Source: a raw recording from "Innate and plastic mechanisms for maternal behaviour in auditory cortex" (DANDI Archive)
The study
The authors image calcium in excitatory or inhibitory neurons of the auditory cortex of female mice while playing pure tones, recorded ultrasonic pup distress calls, or calls morphed to be faster or slower. They ask how much of the cortex's sensitivity to pup calls is innate, and how experience with pups and oxytocin shape it.

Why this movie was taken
It is one of many recordings from virgin females co-housed with a mother and litter and tested for pup retrieval every 12 h, imaged as naive, at first retrieval and 24 h later. This one is from first retrieval (C57BL/6). Prototypical calls, with the most common interval between syllables (71b, j6a and 61f in the session name), were played; sound times are not stored. One grey panel: in vivo two-photon imaging of a calcium indicator (name not recorded) in excitatory neurons, brighter as calcium rises. Excerpt of raw frames 644-877 of 1220, about 0.26 s per frame, 0 to 59.14 s. Three-frame running mean (0.8 s), light smoothing, fixed contrast. No motion or bleaching correction, so the field may shift or change focus. Scale and orientation are not recorded. Not chosen for its content; it may be uneventful.

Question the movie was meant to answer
Do excitatory neurons in auditory cortex change their calcium signal while prototypical pup calls are played at this stage, and if so which cells and when?

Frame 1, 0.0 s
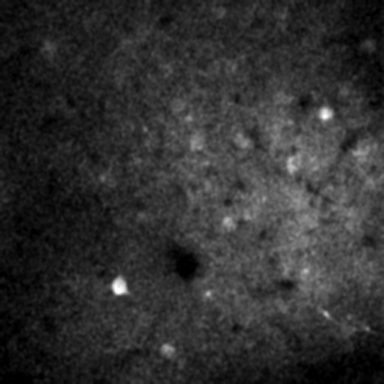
Excitatory (pyramidal) neurons of the auditory cortex sit here in a felt of dendrites and axons, threaded by vessels. When such a cell spikes, voltage-gated channels admit calcium, which binds the indicator and brightens the soma. The signal rises quickly and decays over roughly a second, so at 0.26 s per frame it follows bursts rather than single spikes. Sound-driven input from the auditory thalamus and neighbouring cortex, shaped by local inhibition, decides which cells fire. In this virgin female at first retrieval, the recording asks which cells respond to prototypical pup calls. In other work, pairing calls with oxytocin shifts the balance of excitation and inhibition towards stronger call responses.

Most neurons now look near baseline: a few somata stand only slightly above diffuse neuropil, and one forms a partial ring, as expected when indicator fills cytoplasm but spares the nucleus. Two compact somata are far brighter; one frame cannot separate firing from heavy indicator expression or poor health, where the nucleus fills too. A thin bright beaded process is probably a dendrite or axon. The large dark hole is probably a vessel in cross-section, since blood carries no indicator; the smaller gaps may be capillaries or unlabelled cells.

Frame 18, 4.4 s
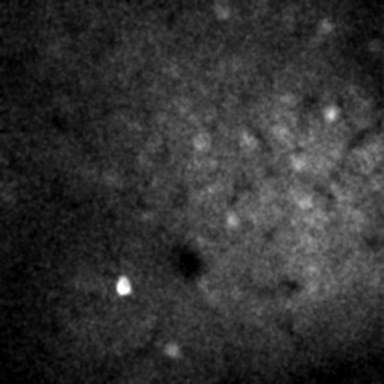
Before the brain moves, calcium probably rises modestly in several excitatory neurons together. Between about 1 and 3 s the neuropil brightens by roughly 8% across most of the field while landmarks hold their places. Neuropil signal pools calcium in many axons and dendrites, so a broad rise suggests that much of the local network became more active. The brightest soma, already bright at the start, strengthens further between 2.3 and 3.1 s, and the partly ringed neuron shows a fuller ring by 3.6 s. The soma stays bright far longer than a single burst's decay, so heavy expression or sustained calcium probably adds to this. The beaded process fades within the first two seconds in the same steady plane, so calcium clearance is a good explanation.

From about 3.8 s the tissue shifts sideways, and by 4.4 s the bright upper soma has dimmed and blurred and the ringed neuron's centre has filled, so the plane has probably also moved in depth. One faint soma near the upper edge emerges at 3.6 s and persists; a modest calcium rise or the start of this movement could reveal it.

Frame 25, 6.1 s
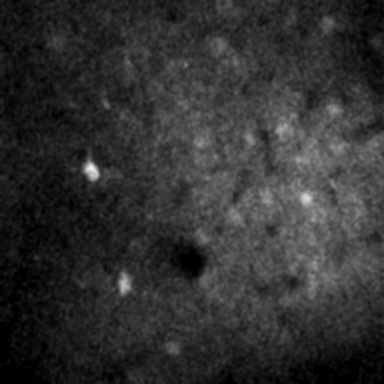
The brain is still moving through the focal plane, so different parts of the excitatory neurons are being sampled, and no convincing call-driven calcium response stands out. Between 5.1 and 6.1 s a soma on the dim side of the field goes from barely visible to one of the brightest. It sharpens as it brightens and shows a thin process at one end, probably the base of a dendrite. That fits a cell body entering the section, though firing could add to the rise. It is a different cell from the bright upper soma, which keeps fading in its own place on the other side of the field.

Over the same interval the other very bright soma dims and narrows from a plump body to a slender profile, as if cut nearer its edge; calcium decay alone would not change its outline. The vessel's cross-section widens, and one neuron briefly shows a ring around its nucleus near 5.6 to 5.9 s. One soma among the denser neuropil becomes brighter from 5.6 s and stays so; this could be a modest calcium rise, but refocusing is equally possible.

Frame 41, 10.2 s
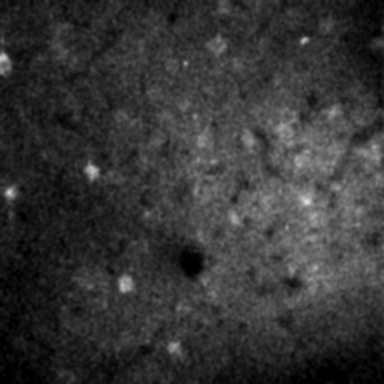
The brain makes a brief excursion in depth here and then settles, which explains most of what the neurons appear to do. The soma below the vessel, another near the field's lower edge and one beside the dense neuropil all lose much of their signal by about 7 to 8 s and recover by 9.2 to 9.7 s. Firing would not dim three separate cells and restore them together, but a plane leaving and re-entering them would.

The soma in the dense neuropil brightens between 6.1 and 6.9 s, stays high to about 8.2 s and falls by 9.0 s. Repeated firing followed by calcium extrusion could produce this, but its plateau spans the same excursion, so it is a weak transient candidate. The very bright dim-side soma peaks near 8 s and fades over the next two seconds, again as the plane changes. By 10.2 s two cell bodies appear at the edge of the field, probably carried into the section. The neuropil brightens gradually as the tissue settles, so this slow rise cannot be read as shared activity.

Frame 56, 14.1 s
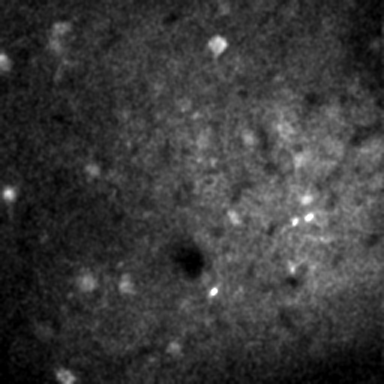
Calcium probably rises across the local network at about 14 s, in fine processes, one soma and the neuropil together. Three compact spots, each far smaller than a soma, light up between 13.3 and 14.1 s: two in the dense neuropil and one beside the vessel. They are probably dendrites or axons cut across, and spikes or local dendritic events could fill them this quickly. The soma near the upper edge brightens within about 0.3 s of them, with a short process. Over the same second the neuropil gains about 6% across most of the field. In visual cortex, neuropil signal reflects pooled activity of many axons and dendrites [PMC5519560], so a shared input or a shared burst would fit.

Refocusing is a poor explanation: the tissue shifts by less than a pixel, the vessel's profile does not widen, and static landmarks stay as alike as in quiet periods. Earlier, the upper-edge soma shows a smaller rise at 11.5 s and fades by 12.8 s, so it may fire more than once. The dense-neuropil soma only fluctuates. No call can be assigned.

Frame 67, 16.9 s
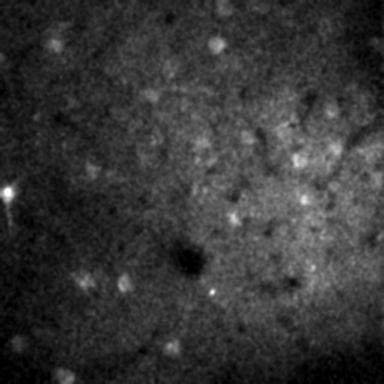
The neurons and processes that lit up at 14 s are probably clearing their calcium, since the plane now stays steady. The paired spots in the dense neuropil dim together from 14.1 s and are almost gone by 15.4 s, a rate that pumps and exchangers in thin branches could produce. The spot beside the vessel stays bright to about 15.4 s and then shrinks, so its calcium lasted longer. The upper-edge soma dims and loses its short process, and the neuropil falls by about 7% over the same time. A parallel decline in soma, processes and neuropil fits the end of a shared event better than each leaving the section separately.

A weaker second rise follows: the neuropil regains about 4% near 16.4 s across most of the field. The bright soma at the field's edge on the dim side rises with it, mainly from 16.4 to 16.9 s, and its straight process, probably a dendrite, becomes clearer. Firing could raise calcium in both, though slight refocusing could add to it. Some cell bodies sharpen meanwhile, so small depth changes are not excluded.

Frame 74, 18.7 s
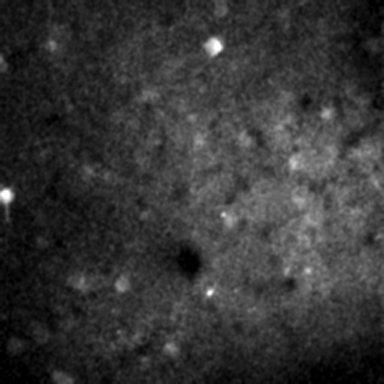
The soma near the upper edge gives the sharpest rise here: it changes little until 18.2 s, then brightens strongly by 18.7 s with much the same outline. A burst could load it with calcium this fast. Other structures change with it: the spot beside the vessel strengthens, and small spots appear in the dense neuropil and beside the soma above the vessel. Both the soma and the vessel-side spot also rose together at 14 s, when the tissue lay in a different position, so a shared input reaching both is a reasonable guess.

Movement keeps this uncertain, because from about 17.5 s the tissue glides steadily sideways. A neuron beside the dark channel shows a ring around its indicator-free nucleus at 17.9 to 18.2 s, then blurs away, as expected if the plane leaves its middle. A soma deeper in the dense neuropil fades too, from movement or calcium clearance. The soma at the dim edge stays bright, favouring heavy expression or sustained calcium over one burst. The neuropil rises only slightly, by about 3%, which the same glide could produce.

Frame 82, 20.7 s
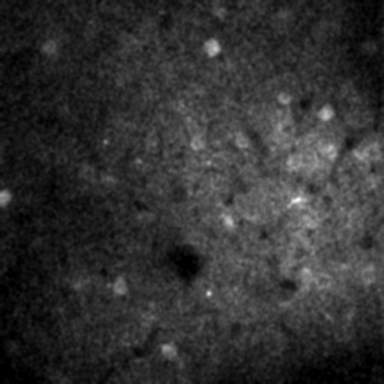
A short, branched process in the dense neuropil gives the most abrupt signal here: it is barely visible at 20.5 s and bright by 20.7 s. A local dendritic spike, or a burst spreading into the branch, could load so small a volume with calcium this fast. The brain has finished its sideways glide by about 20 s and landmarks hold still during the step, which favours calcium entry over a process drifting into the section. Only this branch rises, while the neuropil falls by about 6% from 18.9 s.

Before that, the plane does change. A soma beside a small dark gap emerges by 19.5 s as the tissue settles and persists with a ring around its nucleus, while its neighbour gradually brightens. The bright dense-neuropil soma fades after 19.7 s as an adjacent one appears. The upper-edge soma holds until about 20.0 s, then dims as the spot beside the vessel also shrinks; they rose together, so calcium clearance after a shared event is as good a reading as refocusing. The edge soma loses its process and dims during the glide.

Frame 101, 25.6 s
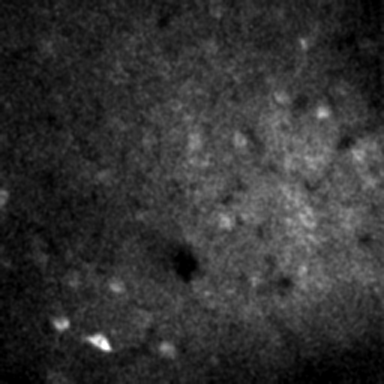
A group of processes and one soma probably fire together near 23 s, giving the best calcium event of this interval. The dim-side neuron beside the vessel rises from 22.3 s, peaks at 22.8 s with a thin dendrite at its base, and fades by about 25 s, while its neighbour barely changes. In the dense neuropil, two compact segments brighten by 23.0 to 23.6 s with faint branches converging on them, then fade over the next second or two. The neuropil, which fell by about 13% to 22.0 s, recovers by 7 to 8% across most of the field. Landmarks stay in place throughout, so shared activity explains this better than refocusing. The branched process seen at 20.7 s fades by 22.3 s, and the upper-edge soma fades to almost nothing, as calcium clearance would predict.

The later change is different. Two neighbouring neurons brighten strongly, one a slanted streak at 24.8 s that fills to an angular body by 25.6 s, the other rising beside it. Joint firing is possible, but nearby somata dim and change outline in the same step, so entry into a moving plane is likelier.

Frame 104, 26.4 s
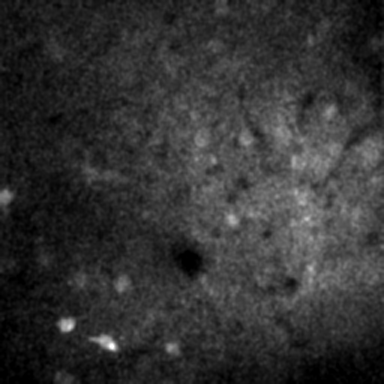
The excitatory neurons show no clear call response here; the brain shifts sideways and probably also in depth, so a different slice of the same cells comes into view. The two bright neighbours on the dim side change in opposite ways. The angular neuron narrows by 26.1 s towards a slanted profile with a thin process, while its partner becomes rounder and fuller by 26.4 s. Calcium decay could dim the first but would not reshape it, so movement explains these changes of outline. It cannot tell whether either cell also fired when it first brightened.

In the dense neuropil, cells blur at 25.9 to 26.1 s, partly because averaging smears movement, then two rounded somata sharpen by 26.4 s, one with a faint ring around its nucleus. A dark, probably vascular channel and small unlabelled gaps sharpen with them, so focus explains this better than firing. The bright upper soma fades meanwhile, through refocusing or calcium clearance. The neuropil changes by only a few percent, which the movement could cause.

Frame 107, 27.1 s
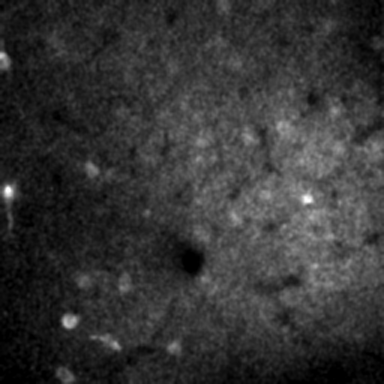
The edge neuron on the dim side brightens steadily from 26.4 to 27.1 s, and its thin process, probably a dendrite, emerges from 26.6 s. Firing could load both with calcium, but the same soma and process appeared together near 16.9 s, so the brain has probably returned to a similar depth. The tissue also shifts slightly, bringing more of this cell and another edge soma into view.

Nearby neurons support a new depth: the angular one fades and thins to a slender streak, while its round partner and a soma below them show brighter rims by 27.1 s, as expected if the plane crosses indicator-poor nuclei. A diffuse patch gives way to a compact soma at 26.6 s.

In the dense neuropil, one compact spot, smaller than most somata, strengthens through 27.1 s as neighbouring somata soften. A local dendritic calcium rise is possible, but so is a bright process cut across. The neuropil brightens slightly, by about 4%, but the plane is still moving, so this cannot be read as shared activity.

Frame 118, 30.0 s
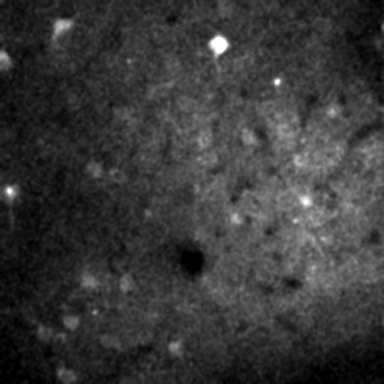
A broad rise in calcium activity probably reaches much of the local network by 30.0 s. Between 28.2 and 30.0 s the neuropil gains about 17%, and almost every patch of the field takes part. Individual cells rise inside this event. The soma near the upper edge goes from faint at 28.9 s to bright with a tapering process by 29.4 s, and saturates by 30.0 s, as a burst loading soma and dendrite would look. A compact spot, probably a process cut across, brightens from 28.9 s, and an angular soma nearby fills out over the same second. The tissue's sideways position holds within about half a pixel, so firing now explains these better than movement, although a slight settling in depth may contribute, since landmarks change a little more than in quiet periods.

The compact structure in the dense neuropil follows its own course: it strengthens to 28.2 s, holds to about 29.4 s and drops by 30.0 s. It also broadens, so it may be a small soma or thick dendrite rather than the fine process I suggested, although saturation can exaggerate its width. The angular neuron on the dim side fades meanwhile.

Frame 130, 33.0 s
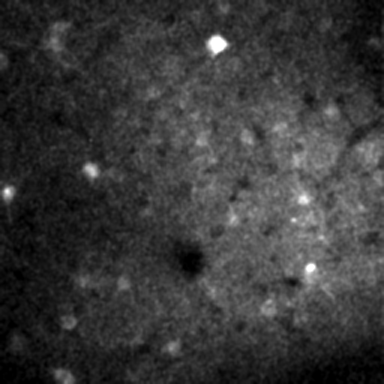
One neuron on the dim side of the field gives one of the better candidates for a calcium transient so far. Its faint soma brightens by 30.5 s, peaks around 31.0 to 31.5 s, then declines through 33.0 s. A burst followed by calcium extrusion and buffering would produce this quick rise and slower fall, and the plane is among the steadiest in the movie. Still, the soma becomes elongated and shows a short process at its peak, then rounds again, so a small change of depth may contribute.

The upper-edge soma stays near saturation throughout. It was hardly visible two seconds before this interval with the tissue in much the same position, so sustained calcium from repeated firing is likelier than heavy expression alone. The neuropil, high at 30 s, falls by about 13% to 32.3 s, as expected when shared activity subsides, then starts to rise again by 32.8 s. As it does so, a compact body near a dark gap in the dense neuropil brightens abruptly, between 32.5 and 33.0 s. A ringed neuron emerges nearby, so refocusing may add to this, but the shared timing favours firing.

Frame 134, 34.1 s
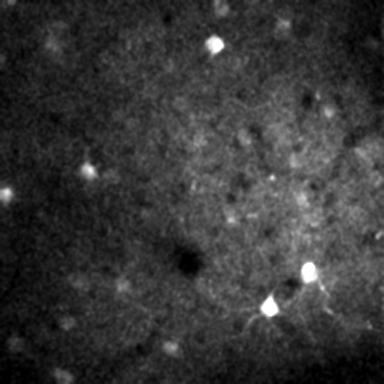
Two neighbouring pyramidal neurons beside the small dark gap probably fire strongly here, giving the best calcium-transient candidates so far. The lower cell is a faint ring around its nucleus at 33.0 s. It brightens in place from 33.3 s and becomes a very bright, pointed soma by 33.8 s, with thin processes, probably basal dendrites, spreading from it. Its partner, already bright as a compact cap, fills out by 33.5 s, and its branches also brighten. Voltage-gated calcium entry during a burst could load somata and proximal dendrites this way; the running mean may slow the apparent rise.

The pair fires within a wider event. The neuropil brightens across nearly the whole field and peaks at 33.3 s, about 18% above its level at 32.3 s and the highest in the movie so far. Common input to many cells would fit, with this pair recruited most strongly among the cells in view. The gap and large vessel barely change. The tissue drifts slowly, fine neuropil spots are replaced and a dim-side soma shows a process, so depth may add a little. There is no known link to a call.

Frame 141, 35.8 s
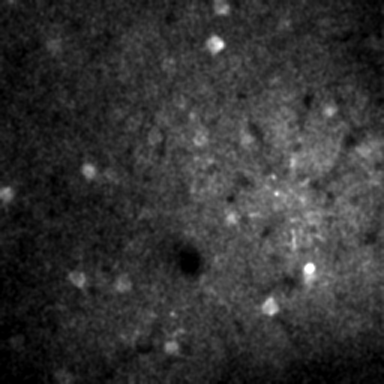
The lower neuron beside the small gap is probably clearing calcium after its burst. Its soma dims steadily from 34.1 to 35.8 s while keeping its pointed outline, and its basal dendrites fade first, by about 34.6 s. Thin dendrites have more membrane per volume, so pumps can empty them faster than a soma. The partner, which peaked at the same moment, dims more slowly; its upper part stays a bright, compact cap while its lower half fades. It may clear calcium more slowly or keep firing, and a slight change of plane may add to its altered shape. The neuropil falls by about 13% over the same time, as the shared activity subsides.

Above the partner, a short, rod-like process appears at 34.3 s, peaks by 34.6 to 34.8 s and fades by 35.3 s to a faint line that stays in place. A spot and a slanted process in the dense neuropil rise with it. Sideways position is steady, so brief calcium entry into dendrites is plausible, although faint ringed cells emerging nearby suggest a slow depth drift that could expose them. The other bright somata also dim.

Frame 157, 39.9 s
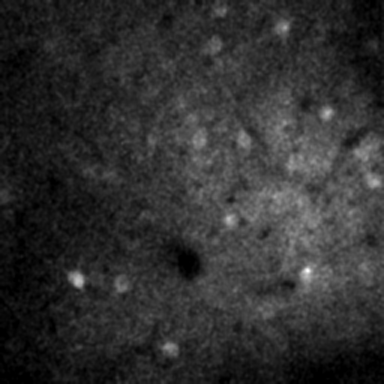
The dim-side neuron below the vessel is probably firing, giving a good calcium-transient candidate. Its soma and thin dendrites brighten together between 35.8 and 36.6 s, stay bright to about 39.2 s and fade by 39.9 s, while its neighbour barely changes. Such a plateau would need repeated bursts, although a slight depth change could also expose the dendrites.

In the dense neuropil, a row of beads, probably one dendrite or axon, flashes near 37.1 s and returns to a faint line by 37.9 s. Nearby processes hold their places, so this favours local calcium entry over drift.

The lower neuron beside the small gap dims gradually back to a nuclear ring and by 39.9 s is barely above its surroundings, consistent with slow calcium clearance after its burst. A small shift of the tissue follows by 39.9 s: fine processes disappear, the upper-edge soma, which has faded steadily, is now a faint ring, another soma emerges near it, and a slanted edge process gives way to a round soma. The neuropil shows no shared rise.

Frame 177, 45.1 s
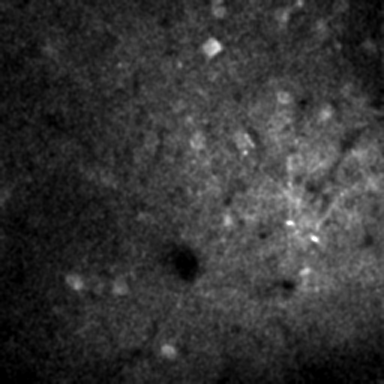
Much of the local network becomes active together at about 45 s, the clearest shared calcium event so far because the plane is steady. From 43.8 to 45.1 s the neuropil gains about 10% across nearly the whole field. The soma near the upper edge goes from barely visible at 44.3 s to very bright by 45.1 s, where its faint ring sat at 39.9 s, as a burst could do. In the dense neuropil, thin processes, probably dendrites, converge towards two very bright short segments, loaded within about 0.3 s of the soma. The same segments and converging branches lit up near 23 s, so one set of dendrites was probably recruited twice.

The tissue hardly moves and its landmarks look as alike as in quiet periods, so common input fits better than refocusing. The upper soma also peaked with fine spots at 14.1 s, when the tissue lay in another position, which strengthens that view.

Earlier, the bright dim-side neuron fades, mostly by 42.5 s, consistent with calcium clearance or defocus. Spots below the vessel flash at 43.3 s and largely vanish by 44.3 s, probably a brief dendritic event or a passing process.

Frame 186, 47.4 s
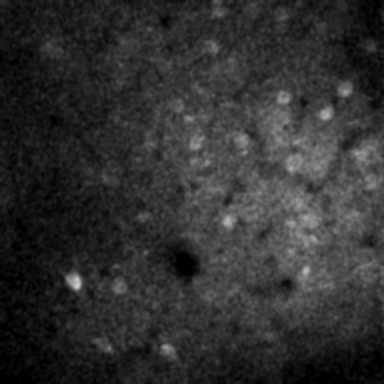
The dim-side neuron beside the vessel joins the shared event, giving one of the strongest calcium-transient candidates so far. Its soma and several radiating dendrites brighten together between 45.1 and 45.6 s, about half a second after the upper-edge soma, while its neighbour stays faint. The dendrites largely fade by 46.6 s and the soma dims more slowly, as expected if thin branches clear calcium faster. This cell brightened with its dendrites near 36.6 s and, more weakly, with the converging dendrites near 23 s, so it probably fires repeatedly.

In the dense neuropil, three compact spots around a faint soma flare by 45.6 s and are nearly gone by 47.1 s, the lowest lasting longest. The spots keep their places beside a steadily ringed neuron, which favours local calcium entry into fine processes. The converging dendrites fade next, then their bright segments.

The upper-edge soma falls to about a third of its peak by 47.1 s and the neuropil loses about 9%, in step and in a steady plane, so calcium clearance explains both. Other somata emerge from 46.6 s, which could be new activity or slight drift.

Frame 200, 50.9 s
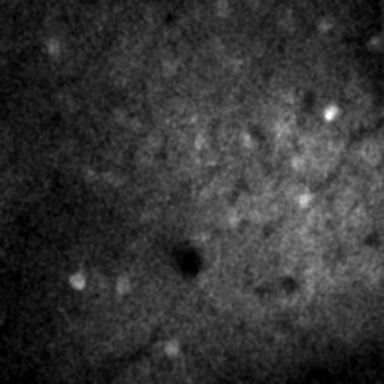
A compact soma in the upper dense neuropil probably fires repeatedly, giving one of the clearest calcium-transient candidates in the movie. It is modest at 47.4 s, brightens in place to saturation by 47.9 s, stays high to about 50.4 s and dims by 50.9 s. Its two flanking neighbours show no comparable rise and keep their places at onset, which argues against a focus change. A plateau longer than one burst's decay suggests sustained firing, though saturation hides its true peak.

In the same step, a long curved process at the field's edge flares along a line already faintly visible, then fades by 49.7 s. This fits calcium entry and clearance in a dendrite or axon. A dim-side soma far below the vessel also brightens briefly. All three rise within about 0.3 s of each other, which could reflect common input, but the neuropil gains only about 4%, so few cells may be involved, and no call can be assigned.

By 50.9 s ringed neurons fade and another soma appears as the tissue shifts, so depth change probably contributes to the plateau's end and to a broad brightening of the neuropil at that moment.

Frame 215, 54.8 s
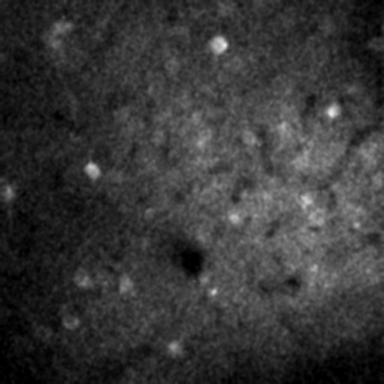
A shared calcium rise probably builds towards 54.8 s, after the brain has settled in a new position. From 53.0 to 54.8 s the neuropil gains about 15% over almost the whole field, while landmarks look as alike as in quiet periods. A compact soma on the dim side emerges by 53.5 s and brightens in place through 54.8 s. A small spot beside the vessel and a neuron below the vessel's level, which gains a clear nuclear ring, brighten with it. Common input would fit this better than depth drift, though slow drift may add to single cells.

Earlier changes are less certain. The neuropil is also high near 51.2 s, but the tissue is shifting then, so this may be movement. A soma near the upper edge is barely visible at 50.9 s, faint at 51.7 s and bright by 52.2 s, as the shift ends. Two flanking neurons deeper in the neuropil hold their places through its rise, so a burst is plausible, and the long plateau would need repeated firing. The bright dim-side neuron fades mostly by 52.7 s, through calcium clearance or defocus.

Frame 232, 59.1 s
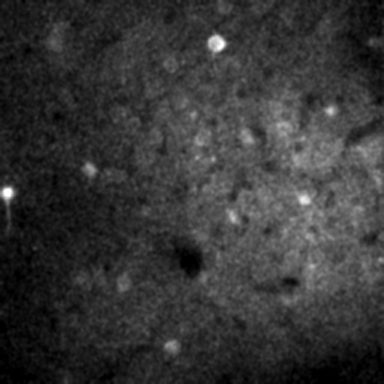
A pyramidal neuron in the dense neuropil probably fires a strong burst, giving one of the clearest calcium-transient candidates in the movie. Its soma is faint at 54.8 s, then saturates by 55.6 s with short processes, probably dendrites, radiating from it. The processes are gone by 56.3 s while the soma dims slowly through 59.1 s, as expected if thin branches clear calcium faster. Neighbouring cells and dark channels keep their places, which argues against a large focus change. The burst comes as the shared neuropil rise of 54.8 s begins to fall, so this cell may have been recruited late in it.

Other neurons follow their own timing at first: the compact dim-side soma fades, rebounds with a short process at 56.8 s and dims again. The edge neuron brightens from 56.3 s as its process emerges. Then, from about 58.4 s, the edge neuron and the upper-edge soma rise together in place, and the neuropil gains about 7% across most of the field, a smaller shared event. A ringed neuron vanishes early, so slight depth drift remains possible, and without sound times none of these changes can be assigned to a pup call.

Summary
Excitatory neurons of the auditory cortex admit calcium through voltage-gated channels when they spike. The indicator brightens, then fades as pumps, exchangers and buffers lower calcium. Over 59 s most somata stayed near baseline, but the neuropil, whose signal pools activity in many axons and dendrites [PMC5519560], rose and fell across the whole field several times. Gains were about 6% near 14 s, 17% near 30 s, 18% near 33 s, 10% near 45 s and 15% near 55 s. Single somata and fine processes brightened within or close to these rises. The brain also moved through the thin optical section, mainly at 4 to 9, 18 to 20, 25 to 28 and 50 to 52 s, and movement explains many changes then.

The strongest candidates fall in steadier periods. An upper-edge soma and converging dendrites lit up by 45.1 s, followed by a dim-side neuron at 45.6 s. A neuron pair brightened at 33.0 to 33.8 s, a compact soma stayed high from 47.9 to 50.4 s, and a dense-neuropil neuron brightened by 55.6 s. In several of these, processes faded before the soma, as faster clearance from thin branches would predict.

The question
The movie answers this partly. Some excitatory neurons probably changed their calcium signal, best shown at 33 to 34, 44 to 47, 47 to 51 and 54 to 59 s. Cells did not all fire at once, but broad neuropil rises near 14, 30, 33, 45 and 55 s suggest that the local population was repeatedly active together. These rises are unlikely to be changes in illumination, because several steady somata kept nearly the same contrast. Near 45 and 55 s landmarks also held still; slight depth change may add to the rises near 30 and 33 s. Another recording from this mouse, with much less movement, shows similar shared rises.

Whether pup calls drove any of these changes cannot be determined: sound times are missing, the intervals between rises were uneven, and spontaneous network activity would look similar. One excerpt at first retrieval cannot show an effect of experience.

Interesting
1. The tissue may alternate between two resting positions. Landmarks near 0 to 3 s resemble those near 20 to 25 and 37 to 50 s, while those near 10 to 17 s resemble those near 30 and 52 to 59 s, with a sideways step of nearly 2% of the field's width. The edge neuron with its process and a compact body in the dense neuropil are bright mainly in the second. Posture or locomotion could move the brain this way. I am fairly confident; a depth stack, an inert second marker and body tracking would test it.

2. The upper-edge soma may take part in repeated network events. It rose near 14, 29, 45, 52 and 59 s, in both tissue positions, and four of these came with neuropil rises in a steady sideways position. It was nearly invisible at 27.1 s. Depth alone does not explain this. Confidence is moderate; motion-corrected imaging aligned to sounds would test it.

3. One set of dendrites may be recruited repeatedly. The same bright segments and converging branches lit up near 23 and 45 s, each time with the same dim-side soma. A row of beads also flashed alone near 37.1 s, so some events may be local. Confidence is moderate for the repeat and low for local entry. Fast volumetric imaging of sparsely labelled cells would separate local events from spreading bursts.

